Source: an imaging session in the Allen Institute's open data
# When a repeated grating fails to appear, visual cortex signals stripes on a blank screen

A mouse watches the same screenful of moving stripes flash on and off more than two thousand times. Now and then a flash is left out, and nearly a quarter of the neurons recorded in its visual cortex become active, most of them more strongly than for a flash drifting in any direction tested. This looks like a prediction error, the cortex announcing that something expected has not come.

In this mouse the activity also contains a picture. While the screen is uniformly grey, primary visual cortex signals a set of nearly stationary stripes, about as strongly as it signals real ones. Their position can be read on single trials, and it depends on where the eye is pointing. They lie close to where a negative afterimage of the repeated stimulus should lie. Part of what looks like surprise at an absence is therefore probably a response to the imprint left by the stimulus.

## The circuit and the experiment

Primary visual cortex (V1) receives the retina's signals through the thalamus, mainly in its middle layer, layer 4. Many of its cells respond only when light and dark bars fall on particular parts of their receptive fields, so together they report where a striped pattern lies on the retina. The neighbouring lateromedial area (LM) is the next stage and pools over more space.

This Allen Institute OpenScope session followed 1,962 cell bodies for 73 minutes in one 15-week-old male mouse, at four depths between 60 and 395 µm in each area. The calcium indicator, jGCaMP8s, was targeted to the cell bodies of excitatory and inhibitory neurons alike, so the two cannot be told apart. Activity is given as fluorescence in percent above a cell's recent baseline, and changes in percentage points. The mouse had no task and ran, slowly, 8% of the time. Unless stated otherwise, response sizes refer to rest.

For 27 minutes, one grating of vertical stripes, 25 degrees per cycle, drifted for 0.37 s and gave way to grey for 0.33 s. About 6% of presentations came early, came late or were omitted. Before and after this steady block, gratings drifting in 14 directions were mixed at the same rhythm, with occasional omissions and stationary gratings. Later the repeated grating returned with irregular timing, and later still vertical stripes drifted continuously for six and a half minutes.

The cells were ordinary in the usual respects. Seventy percent distinguished the grating directions, 48% had a mappable receptive field, and selective responses began about 0.1 s after a stimulus appeared. Receptive fields lay well inside the screen's edges.

## 1. Nearly a quarter of the neurons respond to a long blank

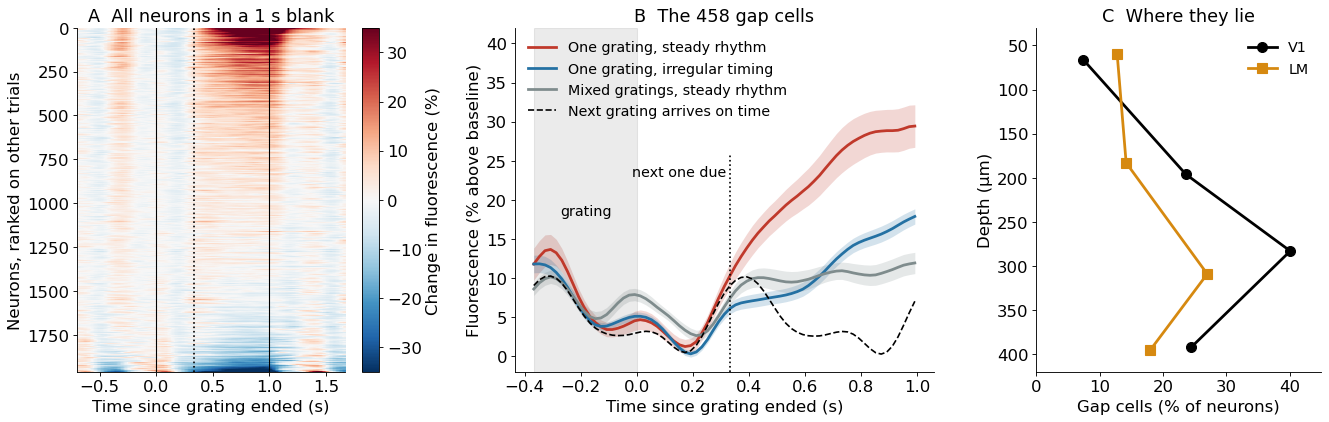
When an omission stretched the blank to about one second, 458 neurons (23%) rose reliably, by more than 10 points over the preceding cycle. I will call them gap cells. Ordinary cycles treated as sham omissions yielded at most two such cells. Gap cells responded again in separate trials where the blank lasted a second because the grating came late, by 21 points on average, and 81% did so individually. In those blanks, 76% were more active than for their best drifting grating before the steady block, and 60% than for their best after it. Another 13% of all neurons fell below their usual level during omissions.

Gap cells were commonest at middle depths. In V1 they made up 7%, 24%, 40% and 24% of neurons at 66, 196, 283 and 392 µm. In LM the series was 13%, 14%, 27% and 18%. The V1 peak lies at roughly the top of layer 4, judged from depth alone. V1's responses to real gratings peaked there too, so the profile says little about where the signal arises.

A steady rhythm alone was not enough. Among mixed gratings, which kept the same beat, a blank of the same length raised gap cells by only 2.8 points before the steady block and 6.5 after it. With the one grating at irregular intervals, where long blanks were common, they rose by 9.4, not reliably more than in the later mixed block. The pattern across neurons did resemble that in the steady block (correlation 0.70). The full response came only with one picture at a steady beat, which also meant the most exposure.

The mouse did not startle: pupil, gaze and running showed no consistent change after a long blank. The steady block kept its lead at matched pupil sizes. Cell bodies brightened about three times as much as the tissue around them, and no cell appeared to be counted in two planes.

This abundance is unusual. In trained mice viewing familiar photographs, omissions mainly excite VIP interneurons, a small inhibitory class, and most excitatory populations show little average response (Najafi, Russo and Lecoq, 2025). Two in five neurons in a plane is too many to be interneurons alone.

## 2. During the blank, V1 signals stripes

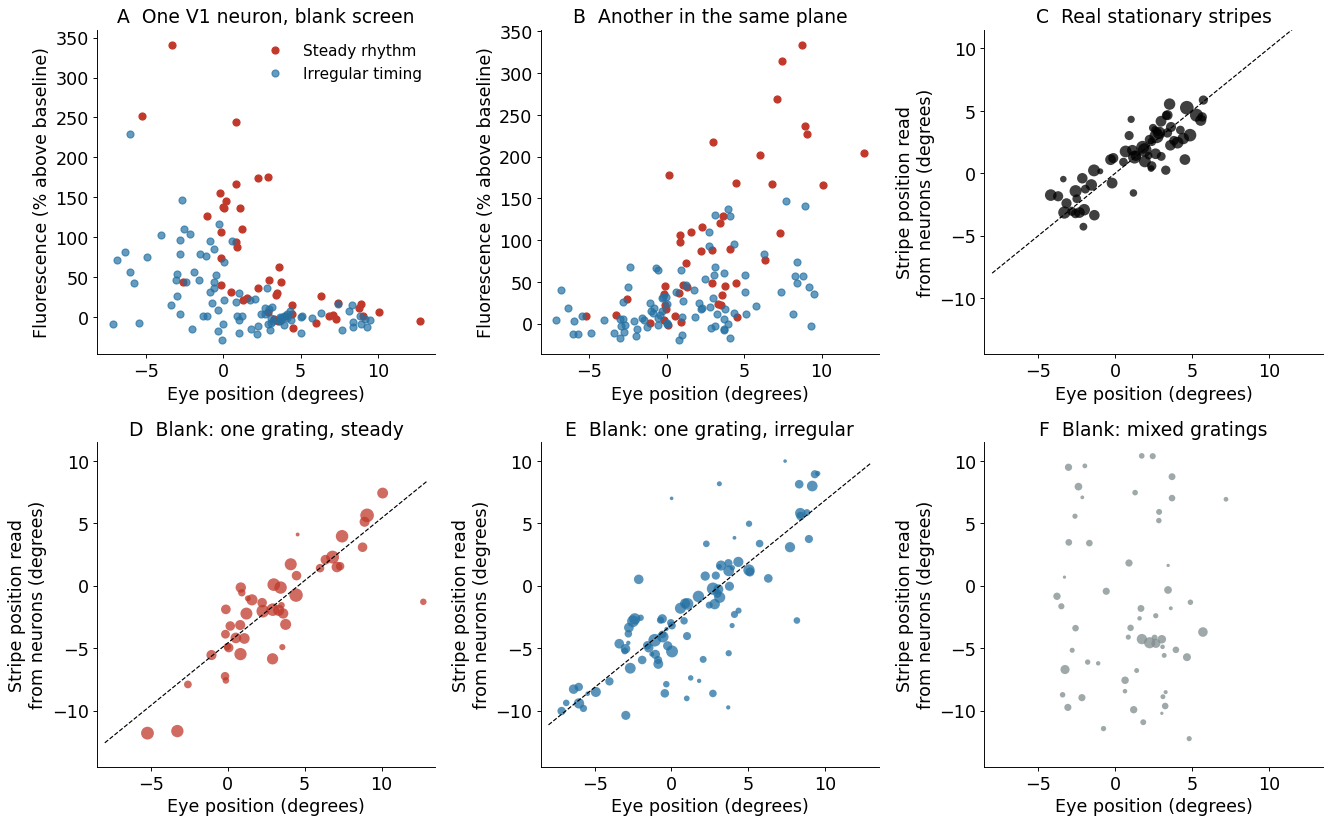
Which gap cells fired depended on gaze. The resting eye made occasional jumps and drifted back over a minute or more, covering about 18 degrees across the long blanks. Some cells responded strongly with the eye to one side and hardly at all with it to the other, and others in the same plane did the reverse (two of the clearest are in panels A and B). These preferences recurred in the irregular block, which began 11 minutes after the steady one ended (correlation 0.64 across gap cells). Yet a grey screen looks the same from every eye position.

The continuously drifting stripes supplied the key. They revealed which stripe position each neuron preferred, so that the population's activity gave the position of real stripes to within about 1.5 degrees. They also set the scale for eye movements. Read in the same way, the activity during long blanks reported stripes too (panels D and E, where larger dots mean a stronger signal).

In the steady block this stripe signal had 94% of the strength evoked by a real, full-contrast stationary grating (95% interval 79–112%). Its position shifted by 1.04 degrees for each degree of eye position (interval 0.71–1.21). The typical single blank fell 1.1 degrees from that relation, the same scatter as for real stripes, and 40 of 46 blanks fell within about 3 degrees. The irregular block repeated the result over 91 blanks, with a slope of 1.00 and 60% strength. In neither block did any of a thousand time-shifted eye records fit as well.

Blanks among mixed gratings gave only 12% strength overall and no reliable relation to gaze (panel F), so the signal is not a general effect of eye position on cortex. Most of those blanks, however, followed other orientations. The ten that followed a vertical grating drifting the opposite way did carry stripes, mainly in the later mixed block and on average half as strongly as in the steady block. One flash can apparently be enough.

Each of the three deeper V1 planes carried the stripes on its own, most clearly at 283 µm. LM carried them less faithfully than V1 (agreement with gaze 0.51 against 0.77, on a scale up to 1), but it was also worse at locating real stripes. That fits a signal passing forward through the ordinary visual pathway and losing positional detail on the way.

## 3. The stripes fit a negative afterimage

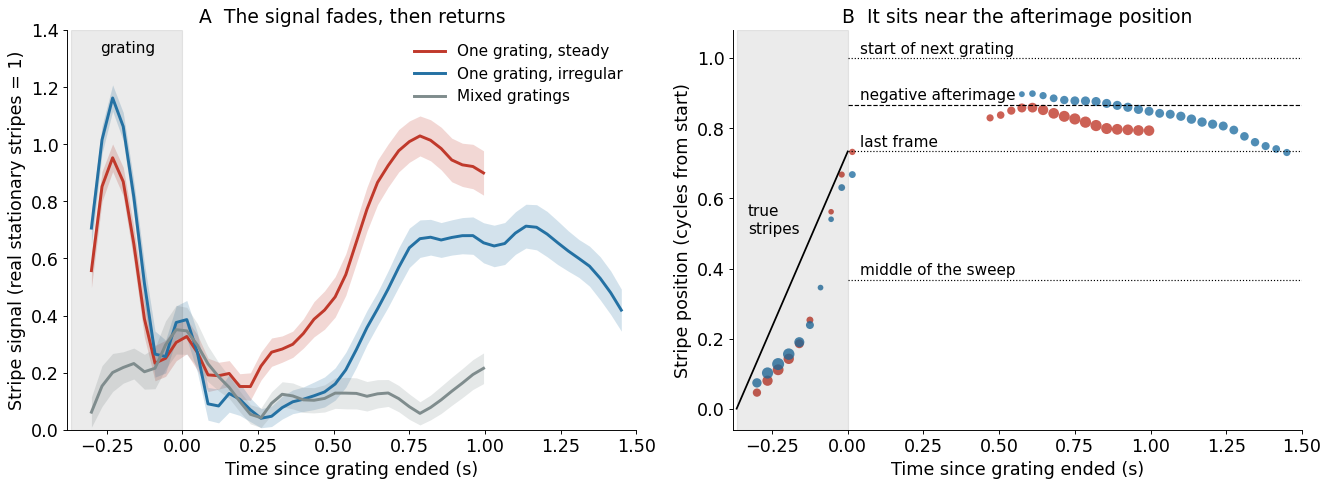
A drifting grating would seem unable to leave an afterimage, because light and dark sweep over every point. But this one always started from the same position and travelled only 0.73 of a cycle. Some strips of retina, set by the direction of gaze, therefore received more light than others in every flash. Averaged over time, the display was a stationary grating of about 17% nominal contrast. Cells adapting to that average should signal its negative when the screen turns grey. The average is centred 0.37 cycles along the sweep, so its negative lies at 0.87.

The neurons placed the stripes at 0.82 cycles in the steady block and 0.88 in the irregular block. The zero of this scale is uncertain by about a tenth of a cycle, so these values cannot exclude a memory of the last frame (0.73) or an expectation of the next grating's start (1.0). The oppositely drifting grating helps, because it started about half a cycle away and ended in nearly the same place. A last frame should then stay put, a starting position should move by half a cycle, and an afterimage should move back by a quarter. In those ten blanks the stripes moved back by about a quarter.

The signal was 0.63 times as strong in the irregular block as in the steady one (interval 0.52–0.79), roughly in proportion to the grating's time on screen (31% against 51%). But it did not need long to build: it was at full strength across the irregular block's first five long blanks, all within about 11 s. Repetition probably adds to a trace that each flash leaves.

The signal was not leftover calcium from the last flash. It almost vanished 0.2 s after the grating ended, then regrew to a peak at about 0.8 s. Nor was it a replay of the missing movement. Between 0.6 and 1.0 s it crept backward by less than a tenth of a cycle, while the real grating would have advanced by 0.8.

Other work offers a mechanism. Retinal ganglion cells give rebound responses when an adapting image is removed, and human experiments suggest that cortex also contributes to afterimages (both are discussed by Dong, Holm and Bao, 2017). My guess is that the imprint here forms in the retina or at the thalamic input, and that V1 treats it as an image. Nothing in this recording locates it, excludes a ghost on the monitor itself, or shows that the mouse perceived it.

Several observations fit less well. The backward creep continued in longer blanks, and only one of four blanks after a single stationary grating showed a clear negative. The signal also began earlier in the steady block, which could reflect either a stronger imprint or a sense of timing.

The decisive test would be a sudden eye movement, since an afterimage should keep its old place on the retina. Most such movements came with locomotion, when the stripe signal fell to a quarter of its resting strength or less. The few usable trials gave no clear answer.

## 4. The afterimage does not explain all the gap activity

Gap cells, 28% of V1's neurons, supplied about 60% of its stripe signal, although it could still be read without them. Gap response and stripes waxed and waned together from trial to trial (rank correlation 0.64). But they parted in time. In the longest blanks the stripes were fading by 1.5 s, while the gap cells' mean activity was still rising.

The blank also recruited cells that vertical stripes should hardly drive. Gap cells made up 15% of tuned neurons preferring orientations near the repeated one, and 28% of those preferring orientations more than 45 degrees away. That imbalance mostly reflects where the cells started. Against their start-of-session baseline, the first group, already driven by the grating, went from 15% to 16% in the blank, while the second went from 8% to 15%. Both ended about equally active, although the half of the population leaning towards vertical supplied 82% of the stripe signal.

The blank therefore probably uncovers two things. One is a patterned afterimage. The other is a broader rise, perhaps a release from inhibition between differently tuned neurons; with no long spell of grey for comparison, it could be a return to spontaneous firing. A true prediction error could also be part of it. Experience-dependent responses to omitted sequence elements have been reported in V1 after days of training (Knudstrup, Martinez and Gavornik, 2024, a preprint).

Gap cells formed no patches. Beyond 25 µm, neighbours were no more alike in their gap responses than distant cells. Moment-to-moment activity was only weakly local: pair correlations fell from 0.10 within 25 µm to 0.06 at 200–400 µm, and were 0.03 between areas. The effect seems to follow each cell's own inputs more than its neighbourhood.

## 5. A mistimed grating is treated much the same whether or not it is surprising

A grating that came early, after only 0.13 s of grey, evoked more activity than a punctual one in 304 neurons and less in 12. In cells driven by that grating, firing inferred from the calcium signal rose by about 40%. But it rose by about 35% after the same short interval in the irregular block, where there was no rhythm to violate. No neuron showed a reliably different effect in the two blocks.

The same held for slightly late gratings. After a full second of grey, 17 neurons showed a larger effect in the steady block, plausibly because their gap response spilled over. With only about 30 trials per interval, modest timing signals could have been missed. The early boost follows the interval itself and was as large in cells preferring other orientations. It peaks about 0.3 s after the previous grating ended, so it probably rides on the rebound described next.

The identity of the previous grating mattered little. In mixed sequences, a cell's inferred firing to its preferred grating was 5–7% lower after a similar orientation than after a perpendicular one, a difference within the noise.

## 6. At rest, the cortex rebounds just as the next grating is due

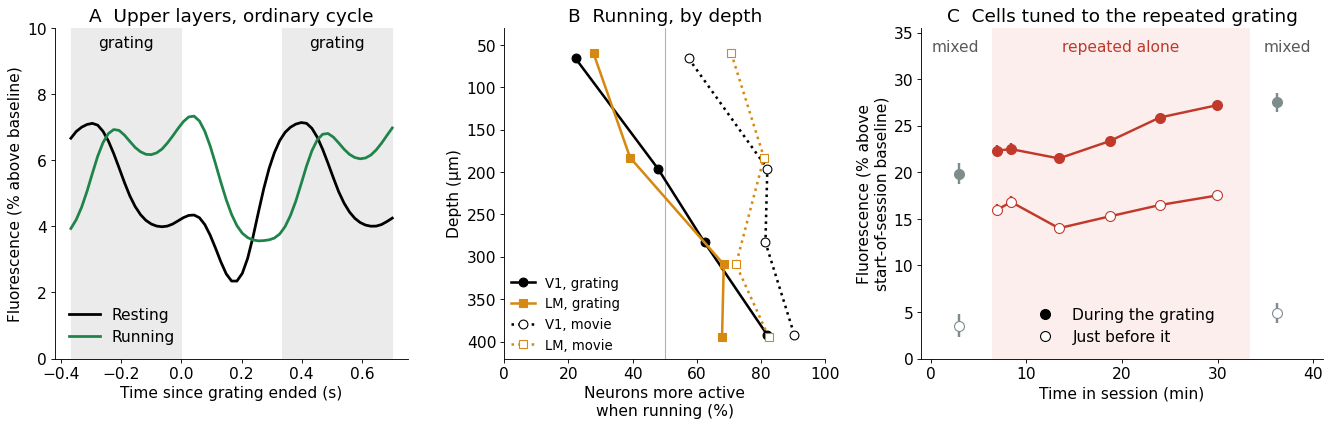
After an ordinary grating ended, neurons in the upper 200 µm fell to a trough at 0.17 s. They then climbed from about 2% to 7% above baseline by the moment the next grating appeared (panel A), ending more active than in the latter half of the stimulus. Deeper neurons climbed too, from 2% to 6%.

This resembles anticipation, but a similar climb occurred at the same delay in the irregular block (3.6 points). It is most likely a rebound from inhibition whose delay happens to match the rhythm. Familiar stimuli are known to set off oscillations of about 5 Hz in mouse V1 (Gao, Lim and Chubykin, 2021), and this may be one cycle of a related process.

Running abolished the climb and left activity that simply followed the grating. In the eight long blanks during running, the gap response was roughly halved. Running also shifted activity downward through the cortex (panel B). In V1, 23% of the shallowest neurons were more active during running, against 84% of the deepest. In LM the figures were 28% and 69%. During a later movie, however, running favoured even the shallowest neurons (57% in V1, 71% in LM). A plausible reading is that arousal sustains the deep layers while removing the rebounds by which flashed gratings drive the superficial ones at rest.

## 7. Two thousand repetitions do not wear the response down

A group of 190 cells tuned to the repeated grating reached 20% above their start-of-session baseline when it first appeared among mixed gratings (panel C). They reached 22% in the first minute of the steady block, 27% late in it, and 28% once the gratings were mixed again. Cells tuned to other directions gained as much between the two mixed blocks, so this slow rise suggests a change of state or drift in the recording rather than learning.

What repetition changed was the level between flashes, which stood at 14–18% against 4–5% among mixed gratings. Each flash thus added only 6–10 points instead of 16–23. The smaller step was present within 20 s. It may reflect fast adaptation, or calcium and firing that linger from one flash to the next.

The gap response also settled early. The first three long blanks, all within about 40 s of the block's start, gave 1, 13 and 0 points. The fourth, at about a minute, gave 28, and there was little further growth. Neither change looks like a rhythm being learned over half an hour.

## What this one mouse shows

After repetition of one grating, a blank screen evoked a strong, spatially exact pattern in V1 that depended on gaze and survived the loss of rhythm. That much is measured, in two separate blocks. That the pattern is an afterimage is the simplest explanation, and it makes a prediction. If each grating drifted through a whole cycle, the stripes should largely disappear from the blank. Whatever gap response remained would be a better candidate for an expectation.

